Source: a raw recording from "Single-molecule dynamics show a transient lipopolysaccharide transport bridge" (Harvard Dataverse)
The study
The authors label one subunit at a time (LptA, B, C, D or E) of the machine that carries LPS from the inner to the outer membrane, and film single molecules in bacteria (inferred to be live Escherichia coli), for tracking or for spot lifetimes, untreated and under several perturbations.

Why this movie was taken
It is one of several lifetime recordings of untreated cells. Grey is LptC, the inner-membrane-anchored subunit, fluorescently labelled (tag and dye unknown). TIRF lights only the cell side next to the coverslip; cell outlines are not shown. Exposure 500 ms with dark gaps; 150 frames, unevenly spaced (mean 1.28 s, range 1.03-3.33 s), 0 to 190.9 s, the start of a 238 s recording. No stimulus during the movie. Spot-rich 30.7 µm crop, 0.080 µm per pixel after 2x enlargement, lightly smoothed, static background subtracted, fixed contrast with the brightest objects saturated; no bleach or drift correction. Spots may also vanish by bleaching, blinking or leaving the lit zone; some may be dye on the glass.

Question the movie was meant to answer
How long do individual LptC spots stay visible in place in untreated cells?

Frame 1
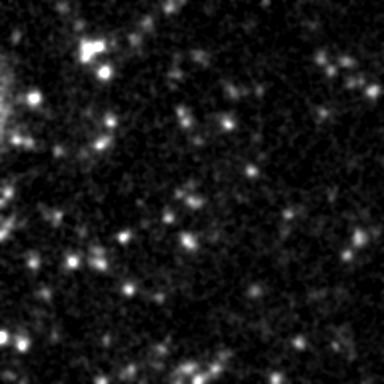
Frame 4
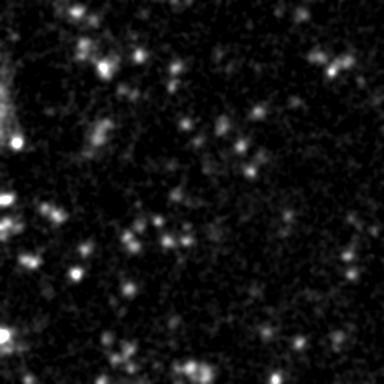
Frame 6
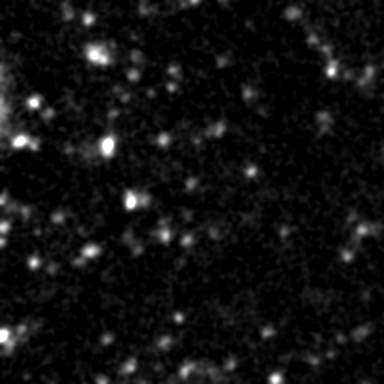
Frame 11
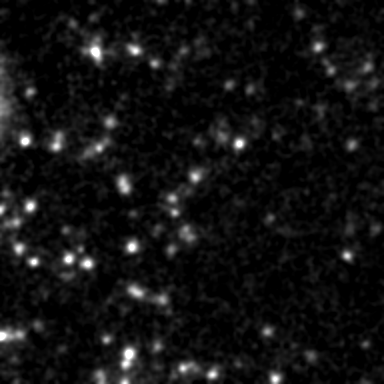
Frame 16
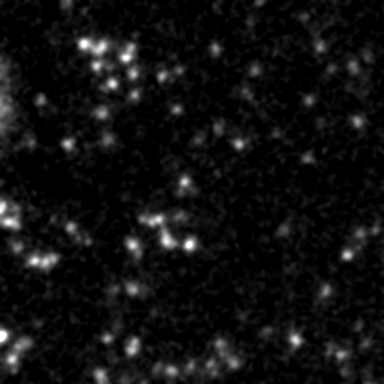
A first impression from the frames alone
LptC holds seem to become less likely to end the longer they have lasted. The summary counts are 61 stays of at least 5 exposures, 21 of at least 10, 7 of at least 20, and one of 53. Average loss is about 0.21 per exposure between 5 and 10, and about 0.11 between 10 and 20. A single population ended only by uniform bleaching would keep a constant rate. The slowing suggests at least two held states, for example LptC in a transporter alone and LptC in a complete bridge (inference), and the oldest stays then cap the bleaching rate. The numbers in the tail are small. Linking errors, cell-to-cell differences and uneven TIRF depth could also give a mixed curve.

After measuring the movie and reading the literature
Slowing spot loss need not mean two states
Stationary-looking LptC spots do become less likely to vanish the longer they have lasted, but drifting spots and missed detections around a single kind of held molecule can give the same curve, so these recordings cannot show that there are two kinds.

LptC is tethered in the inner membrane and can drift, or be held by the lipopolysaccharide machine. If one kind of held molecule were lost by one uniform process and tracked perfectly, its chance of vanishing would not depend on age. The first reader saw that chance fall and proposed two held states.

The fall is real. In-cell stays lose 0.22, 0.13 and 0.08 per exposure at ages 5-10, 10-20 and 20-40 in this movie (77 stays), and 0.22, 0.12 and 0.07 over four dark-gap LptC movies (337 stays). All five LptC movies opened or given show it, and so does the one LptB movie.

The two-state reading does not follow. No bridge-blocked recording was available, so its key test could not be run. What can be tested is whether one state suffices. Injected holds with a single rate, plus slow diffusers, put on this movie's own time-shuffled frames and passed through the same tracker, returned similar numbers of stays, share of tightly localised stays and falling curve. Single-rate holds alone also slow, because dim spots are missed.

The data lean the same way, weakly. Sorting in-cell stays by their spread in the first five exposures, loose stays slow more than tight ones in four of four dark-gap movies at the main setting; in this movie the 28 tight stays are flat. But the order depends on settings in single movies, and reverses in the one opened 0.5 s LptC movie. My own positive control limits the test further: tight subsets from one-rate and two-rate holds had much the same slowing, ratios 1.79 against 1.76-1.86. The observed pooled tight ratio, 1.25 (0.86-1.80), sits at or below these and does not decide. With gaps closed it is 1.49 (1.07-2.16), and two rates fit better, although gap closing roughly makes half as many chance stays as it finds.

Could processing make the effect? The crop was chosen as spot-rich, which raises crowding, and smoothing and twofold enlargement merge neighbours; these can feed the mixing. TIRF projects a curved membrane, so motion up the side looks like loss. Excerpting to 150 frames was treated as censoring. Unsmoothed originals were not available.

Tight loss per exposure is similar at 0.5 s and about 1.2-1.3 s spacing, hinting that imaging or linking sets much of it; laser settings are unknown.

Seen: a falling loss rate. Inferred: that mixing and missed detections cause most of it, about 60% as mixing. Untested: bridge state, individual cells. Mixed curves from threshold-defined stays are known elsewhere; the source paper could not be read.

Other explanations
A. Two biological held states (transporter alone v complete bridge). For: two-rate residual in pooled tight stays and the 0.5 s LptC movie; two-rate holds plus diffusers fit overall about as well (0.303, 0.150, 0.061; 31% tight). Against: not needed; two-rate holds without diffusers give 68% tight against 38% observed; LptB slows too, though LptB sits in the same complex, so this is weak. About 15%.
B. Broken links, blinks and overlap alone. For: in the main movie a spot of at least half brightness is present one frame after 54% of 28 tight endings, against 9-10% at 25-35 frames; one-rate holds alone slow, and at 0.5 s their tight subset has ratio 1.92. Against: one-rate holds alone give about 70% tight stays against 38%. In the other movies the next-frame return is much closer to the later control (0.39-0.52 v 0.26-0.46). About 15%.
C. Fixed objects or dye on glass. For: other2 has one lasting 150 frames and slow off-cell losses. Against: longest main stay is 39 frames at this setting, and slowing survives removal of fixed sites. About 5%.
D. Brightness or TIRF depth, cell differences. Duration v early brightness rho 0.13, p 0.19; brightness splits mixed. Individual cells were not tested. About 5%.
E. Bleaching as the ceiling rather than the slowing. Tight loss per exposure 0.099 at 0.5 s and 0.10-0.14 at 1.18-1.29 s; per second 0.198 v 0.078-0.113. Suggests imaging- or link-limited loss; laser settings and dates differ.

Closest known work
Nearest opened: PMC5482060, nuclear receptors in live cells; stays defined by a movement limit and minimum length give two-component survival, with the fast part labelled non-specific. Same: curve shape and stay definition. Different: protein, organism, bleach correction. PMC7000831 (opened): mixed binding gives multi-exponential survival, bleaching adds to each rate, time-lapse series separate them, and unregularised fits use fast rates for noise in the first points; no Lpt. PMC10842706 (source; tried, not openable): same protein and data; fit unknown. PMC12498426 (opened): structural; calls interactions among Lpt bridge domains transient and cites the source paper. PMC11458178 (opened): cites it in the introduction. PMC12738788 and PMC13742822 (opened): no match; the second returned only a short text. Left as new: nothing biological, only the caution that this LptC curve does not identify states.

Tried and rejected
Random coincidence without gaps as the cause. Fixed objects as the sole cause. Recurrent sites: sites used once also slow. Brightness as the cause. Tight/loose split as a decisive test: withdrawn after positive controls; three cuts, two thresholds and both gap settings in a check. Corrected error: 'brightness' in a check, the bright/dim rows in a check and spot intensities in a check used the x coordinate; all discarded and redone in checks. A folder other6 was present and analysed in early calls though I did not open it; identity unconfirmed, not counted.

